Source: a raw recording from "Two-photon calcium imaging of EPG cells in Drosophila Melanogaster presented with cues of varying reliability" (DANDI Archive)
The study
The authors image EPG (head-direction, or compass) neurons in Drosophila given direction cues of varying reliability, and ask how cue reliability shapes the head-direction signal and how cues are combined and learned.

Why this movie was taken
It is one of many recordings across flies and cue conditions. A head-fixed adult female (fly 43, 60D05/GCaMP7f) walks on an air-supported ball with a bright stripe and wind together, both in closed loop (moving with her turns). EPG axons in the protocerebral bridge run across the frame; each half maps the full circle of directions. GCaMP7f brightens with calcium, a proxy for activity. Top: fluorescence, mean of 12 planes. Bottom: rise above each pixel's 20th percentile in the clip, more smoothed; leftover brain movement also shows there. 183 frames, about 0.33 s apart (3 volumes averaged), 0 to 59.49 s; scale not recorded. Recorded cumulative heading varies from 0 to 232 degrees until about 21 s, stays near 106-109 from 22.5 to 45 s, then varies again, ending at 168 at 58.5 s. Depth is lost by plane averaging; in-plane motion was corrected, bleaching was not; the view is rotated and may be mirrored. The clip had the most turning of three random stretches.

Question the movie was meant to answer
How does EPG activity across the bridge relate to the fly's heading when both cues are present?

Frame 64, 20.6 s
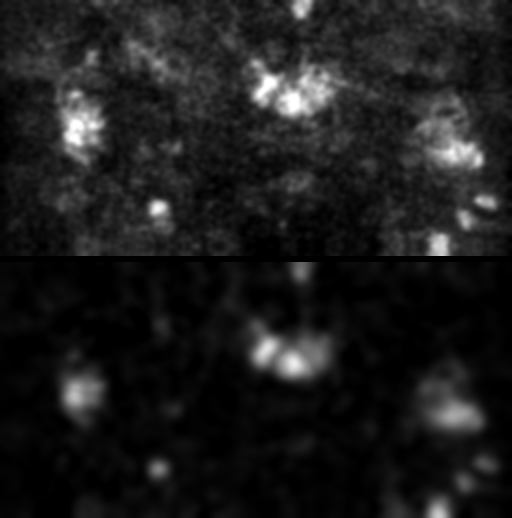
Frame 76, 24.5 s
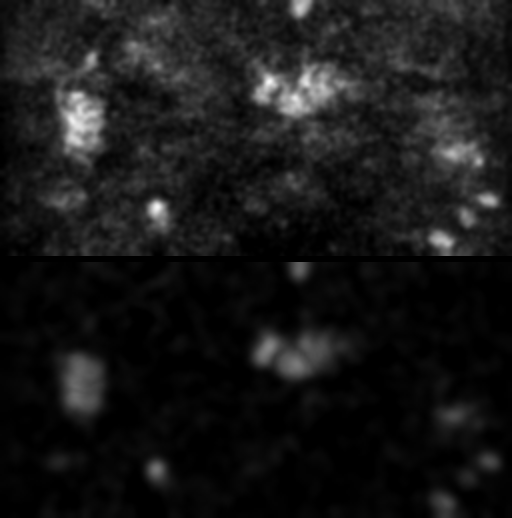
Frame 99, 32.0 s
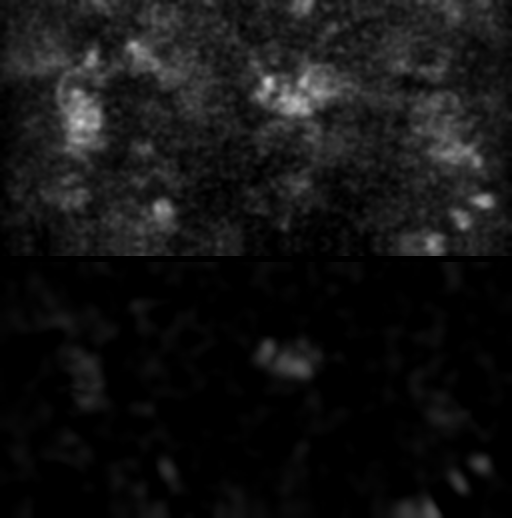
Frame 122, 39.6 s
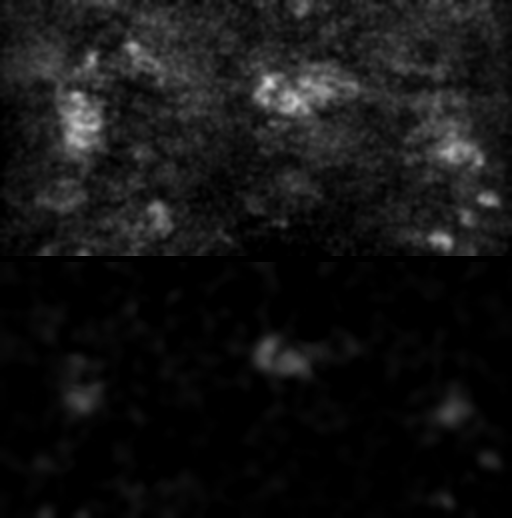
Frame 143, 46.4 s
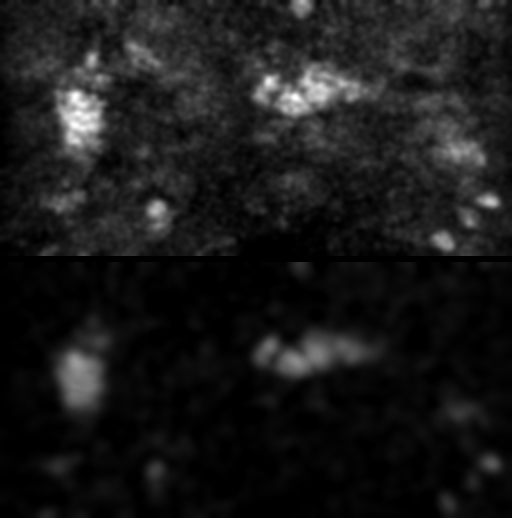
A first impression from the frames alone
The bump stays broader and stronger in the pause than the rise-above-baseline panel shows, because the pause sets its own baseline. In the fluorescence panel the first half's lateral axons and the outward midline axons are still plainly active at 28.8-42.5 s. They are much brighter than when the bump has left them at 18 s. In the rise panel the same axons sit near zero at both times. When the bump is elsewhere, black sharp-edged voids appear beside the midline group (0, 15, 18, 58.5 s), meaning those axons fall below their reference level. Probably the long stay near 109 degrees lifts these pixels' 20th percentile to about the pause level. The recorded fall to about a third, and the apparent loss of the lateral and outward parts, would then be exaggerated. A milder drop still seems real in the fluorescence panel. This changes the main amplitude claim, and comparisons between recordings with different stopping times. It also suggests the compass keeps a full-width bump at rest, rather than shrinking to its midline part.

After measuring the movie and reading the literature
Baseline choice falsely shrinks one resting compass bump
In one recorded pause the fly's compass signal dimmed to roughly half and kept nearly its full width, while a baseline taken from the same clip made it look much narrower and fainter; this combination was not seen in the three other pauses tested.

Two things come first. The full effect was found in one of four pauses tested. And the decisive whole-session baseline could not be computed, because only 60 s clips are available.

In this clip the lower panel makes the resting compass bump fade to a third and retreat to the midline. The fluorescence disagrees. The left lateral axons read 112 in the pause against 56 when the bump is elsewhere, yet their 20th percentile is 105, so subtraction removes nearly the whole resting bump. The black voids are the same axons falling below that raised level.

I set each segment's baseline from frames with the bump far away and the pause left out. Against 37 turning frames at the same position, amplitude falls to 0.56 and width goes from 142 to 138 degrees; with the percentile it is 0.43 and 140 to 61. Across nine settings amplitude stays at 0.51-0.57 and width changes by -13 to +4 degrees; four intervals exclude zero, so slight real narrowing is possible. A simulated bump dimmed at constant width looks narrowed through the percentile (105 to 72 degrees), though its turning width does not match the data; a simulated true collapse remains visible with the off-bump baseline.

The other pauses limit this. In the same fly with wind alone, the percentile again exaggerates dimming (0.31 against 0.54-0.58), but width falls to 88-120 degrees even off-bump. In fly 47 neither pause is distorted, and one shows no dimming (0.98-1.03). Thus "full width at rest" and "half amplitude at rest" are not general here. Dwell time predicts a higher percentile in five of five other movies, but that is largely expected by construction. Even without the pause the percentile stays partly raised, since the fly also turned around this heading.

Processing is the source of the false narrowing: a percentile of a short excerpt, chosen for its turning, containing a long stop. Averaging of planes hides any z motion, and background falls slightly (36 to 31), so a small optical share of the dimming is not excluded.

What is seen is the dimming and the baseline effect. Its cause is untested; translation is not recorded. The nearest paper, PMC5440168, already reports E-PG amplitude but not half-width varying with angular velocity, and PMC9729112 ties amplitude to rotational speed and dopamine. Little is left as new beyond the size of this bias in one clip. Whether the source paper's trial-long tenth percentile is affected is untested.

Verdict: observation confirmed; interpretation supported for this pause, not as a general statement about the compass at rest.

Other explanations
(1) True large collapse to a narrow midline bump: ~4% here; off-bump width change -13 to +4 deg over 9 settings. A small true narrowing (about 5-13 deg) is ~45%: 4 of 9 intervals exclude zero, opposite flank 0.37.
(2) Bleaching or focus drift: ~5%. Off-bump ROIs hold (L2 59 in pause vs 51-57; Rup 68 vs 64-67); amplitude recovers after 45 s. Against me: off-bridge background falls ~36 to 31, and z motion cannot be tested after plane averaging.
(3) Saturation/display: ~1%; 0.09% of pixels at 255.
(4) No real drop: ~1% here; upper bound 0.58-0.60.
(5) Off-bump level too low because turning adds surround inhibition: ~10%; pause profile is near 0 outside the bump.

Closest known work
Nearest: PMC5440168 (opened in passages): E-PG bump amplitude, not half-width, varies with angular velocity; F is the lowest 10% of the trial. Same biology as the corrected main clip; it uses speed bins, not a long pause, and no dwell-baseline test.
PMC9729112 (opened in passages): EPG bump amplitude correlates with rotational speed, largely through ExR2 dopamine neurons; fifth-percentile baseline of the whole experiment. Same direction of change; no width or baseline test in what I read.
PMC7815594 (opened in passages): tonic activity raises the fluorescence baseline and gives negative deviations; same pitfall as the voids, other cells.
PMC8032960 (opened in passages): choice of F0 changes conclusions; other cells.
Left as new: only a worked size of the percentile effect on one compass bump in a 60 s clip.

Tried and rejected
Cannot be run: whole-session baseline (only 60 s clips), the paper's own 10th-percentile trial baseline, per-plane z-motion test, translation speed. Raw fits not relied on for width (R2 0.75 in the pause), though they give amplitude 0.56 and 138 to 127 deg. Left soma falls nearly to its minimum (93 vs 164 early, minimum 79), a larger drop than the axons and against a mild one, but identity unknown. Fly 41 (no long pause) used only for the dwell test; its phase fit is weak (two components 0.69 of variance). Delta F/F off-bump agrees for the main clip (0.55, 151 to 147); Delta F/F P10 gives 0.54-0.59 with width 128-138 to 77-88, so P10 division also distorts width more than amplitude. Two baseline searches found no compass-bump paper.

